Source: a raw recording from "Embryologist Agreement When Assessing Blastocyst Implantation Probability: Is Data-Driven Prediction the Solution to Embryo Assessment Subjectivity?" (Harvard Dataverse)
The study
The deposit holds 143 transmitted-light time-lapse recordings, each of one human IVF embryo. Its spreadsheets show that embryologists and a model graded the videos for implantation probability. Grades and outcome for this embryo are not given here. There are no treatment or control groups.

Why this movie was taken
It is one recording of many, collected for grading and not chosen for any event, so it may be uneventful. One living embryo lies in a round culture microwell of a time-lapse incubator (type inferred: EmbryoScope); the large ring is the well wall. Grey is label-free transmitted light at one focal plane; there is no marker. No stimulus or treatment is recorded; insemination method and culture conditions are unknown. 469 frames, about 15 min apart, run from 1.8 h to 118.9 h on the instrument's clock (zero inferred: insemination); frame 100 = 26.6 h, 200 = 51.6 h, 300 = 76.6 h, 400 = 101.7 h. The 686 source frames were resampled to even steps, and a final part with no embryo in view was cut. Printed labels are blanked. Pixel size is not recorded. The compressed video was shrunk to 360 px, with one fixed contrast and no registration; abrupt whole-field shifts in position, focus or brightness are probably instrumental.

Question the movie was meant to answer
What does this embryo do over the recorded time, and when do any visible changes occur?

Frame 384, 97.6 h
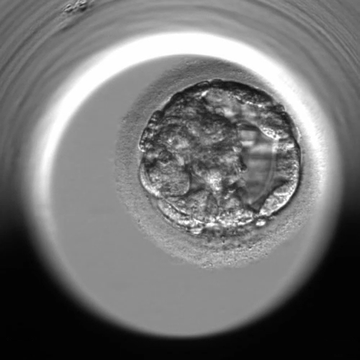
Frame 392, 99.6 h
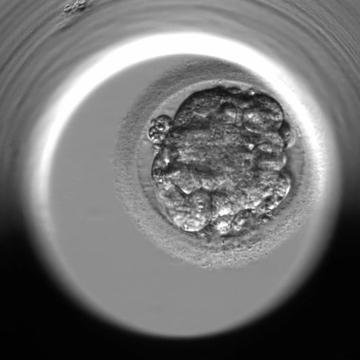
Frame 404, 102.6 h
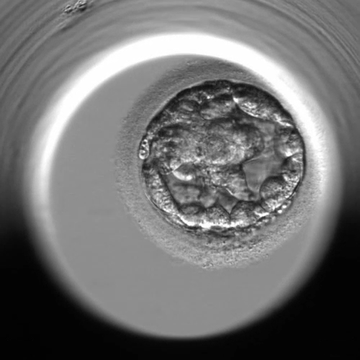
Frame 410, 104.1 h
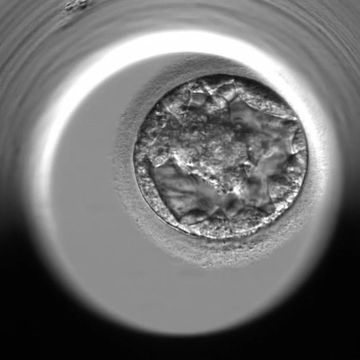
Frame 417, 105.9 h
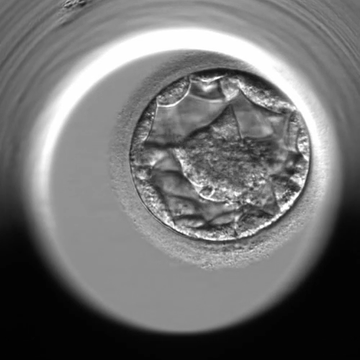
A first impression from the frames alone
The blastocyst's cavity axis seems to reverse after the collapse. Seen: at 97.6-98.6 h the main cavity lies along one wall, with most cells crowded against the opposite wall. After collapse and refilling, the mass is suspended between walls at 105.4-105.9 h. By 108.6-109.4 h it sits against roughly the wall where the first cavity opened, and the large cavity occupies the former cell side. A bulging wall cell at 108.6-109.4 h lies about where the side strand met the wall at 105.9 h, which argues weakly against simple in-plane rotation. Known: in mouse, small lumens coarsen into one, and this helps set the embryonic-abembryonic axis. Inference: the axis may stay plastic and be reset by which pockets win and which tethers yield, so the first cavity site need not predict the final inner cell mass position. Rotation, or trophectoderm seen face-on early, could mimic this.

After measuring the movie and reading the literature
Inner cell clump shifts across a refilled blastocyst
In one human embryo (0 of 2 others that could be compared did the same), the clump of inner cells moved in the image from slightly left of centre to the right, with little detected turning of the outer wall, but this began about five hours after the collapse, and one focal plane cannot show whether its real attachment changed.

What could not be shown comes first. Only one focal plane exists, so a change in the true attachment of the inner cells is untestable here. Wall rotation across the collapse itself (frames 391-400) could not be measured. And 0 of 2 comparable embryos showed a change of side.

The embryo cavitates on its right side at about 95-98 h, collapses at 99.6 h (frame 392), refills, and ends with its presumed inner cell mass on the right, where the first cavity had been. The first reader suggested that the axis reversed after the collapse.

The displacement is there in the image. The tracked mass moves from 0.15 radii left of centre (frames 404-408) to 0.25 radii right (frame 431), and three further tracking variants agree. Simple turning does not explain it: chained wall tracking gives about 4-6 degrees over frames 400-431, and the polar method recovers an imposed 15 degrees. Two cautions apply. Direct matches of the wall over longer spans mostly fail, with weak correlations at scattered angles, and the zona band gave up to 21 degrees. The still wall therefore rests on chained steps and on one persistent wall streak.

The collapse does not look like the moment of change. By frames 388-391 the mass was already central and upper, and a second cavity had opened at lower left. After refilling it is at nearly the same place. The move begins around frame 412, five hours later, as a broad left connection narrows to a neck and then a thread. The smooth cavity on the left grows late, though that measure misses the earlier cavities.

The simplest account is that pockets merge around a mass slung between bridges, and the left bridge gives way. The cause is inferred, and the cells carry no marker. The mass may have been anchored to the right, or above or below the plane, throughout, with only a bridge retracting. Projection alone could then make the axis appear to change.

In MCIS the mass moved further left over the tracked frames, though it later looked more central, untracked; in PQSD it stayed upper left. The third embryo hatched through an opening early. Neither comparable embryo showed a full collapse in sampled frames, so a link to collapse is untested.

The dataset record does not mention this, and the paper was not available. The nearest work opened reports mouse inner cells adhering to the opposite wall after collapse of a hatching portion; mouse pocket merging and human strings are also described. PMC4491087 could not be opened. What remains new is one measured in-plane displacement in one human blastocyst. Other focal planes, and first-cavity versus final-side scoring across the 143 videos, would decide more.

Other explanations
1) In-plane rotation of the whole embryo: chained steps give 4-6 deg, and rounding could hide up to roughly 8 deg more; still too little to carry the mass across. Direct long-span matches are too weak to confirm. Under 5% for frames 400-431; unmeasured for 391-400, where the mass position changed little by eye. 2) Out-of-plane roll or focus change: wall streaks persist through 412-424, but correlations fall at steps 407, 419 and 425; about 12%. 3) Mass always anchored near the right or out-of-plane wall, with only a left bridge retracting, so the true axis never changed: fits everything seen; about 45%, a sub-case of the best explanation. 4) Collapse resets the axis: order fits, timing and the pre-collapse left cavity do not; about 6%. 5) Stage or tracker drift: positions are relative to the fitted ellipse and the trackers agree; under 2%. Projection of a 3D object onto one plane could produce an apparent change of side (rivals 2 and 3); averaging or frame excerpting is unlikely to, since the shift is gradual over about 20 consecutive frames.

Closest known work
Nearest opened: PMC5383253: mouse 8-shaped hatching; after collapse of the part outside the zona, Oct3/4-positive cells adhered to trophectoderm opposite the hatching site, in two blastocysts. Same: inner cells found on a different wall after a collapse. Differs: mouse, outside the zona, immunostained end point. PMC6912163 (opened): mouse; many pockets coalesce to form the abembryonic pole (citing Dumortier 2019 and Motosugi 2005, not opened). Same: pocket merging. Differs: mouse, no side change in the passages read. PMC10366360 (opened): human; strings join ICM and mural trophectoderm; cites Ebner 2020 on strings and collapse (not opened). Same: the thread. Differs: no ICM displacement in the passages read. PMC9366165 (opened): human strings and pregnancy; no displacement found in the passages read. PMC10546075 (opened): collapse meta-analysis; its references include Togashi 2015 (aberrant ICM behaviour and collapse, mouse), PMC4491087, which could not be opened and may be a precedent. PMC6334947 (opened): no relevant passage found. Left as new: only a frame-by-frame in-plane displacement measured in one human blastocyst inside its zona.

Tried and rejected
Texture/Otsu segmentation of the mass caught only its bright lower edge and was discarded. Ellipse fits before frame 400 failed; a hand-set ellipse served for 384-391, and no wall match across collapse was possible. Zona-band lags (to -21 deg, c 0.26-0.92) were set aside because that band shifts over the zona as the embryo expands, but they are a measurement against a still wall. Long-span wall lags with c about 0.1-0.2 and late lags (431-469) were not interpreted. The smooth-area measure misses the early, textured cavities on both sides. Not run: tracking of the mass before collapse, seeds started elsewhere, sub-0.5-deg rotation, and MCIS after frame 414; the call limit was nearly reached. Cannot be run here: other focal planes and the remaining archive videos.

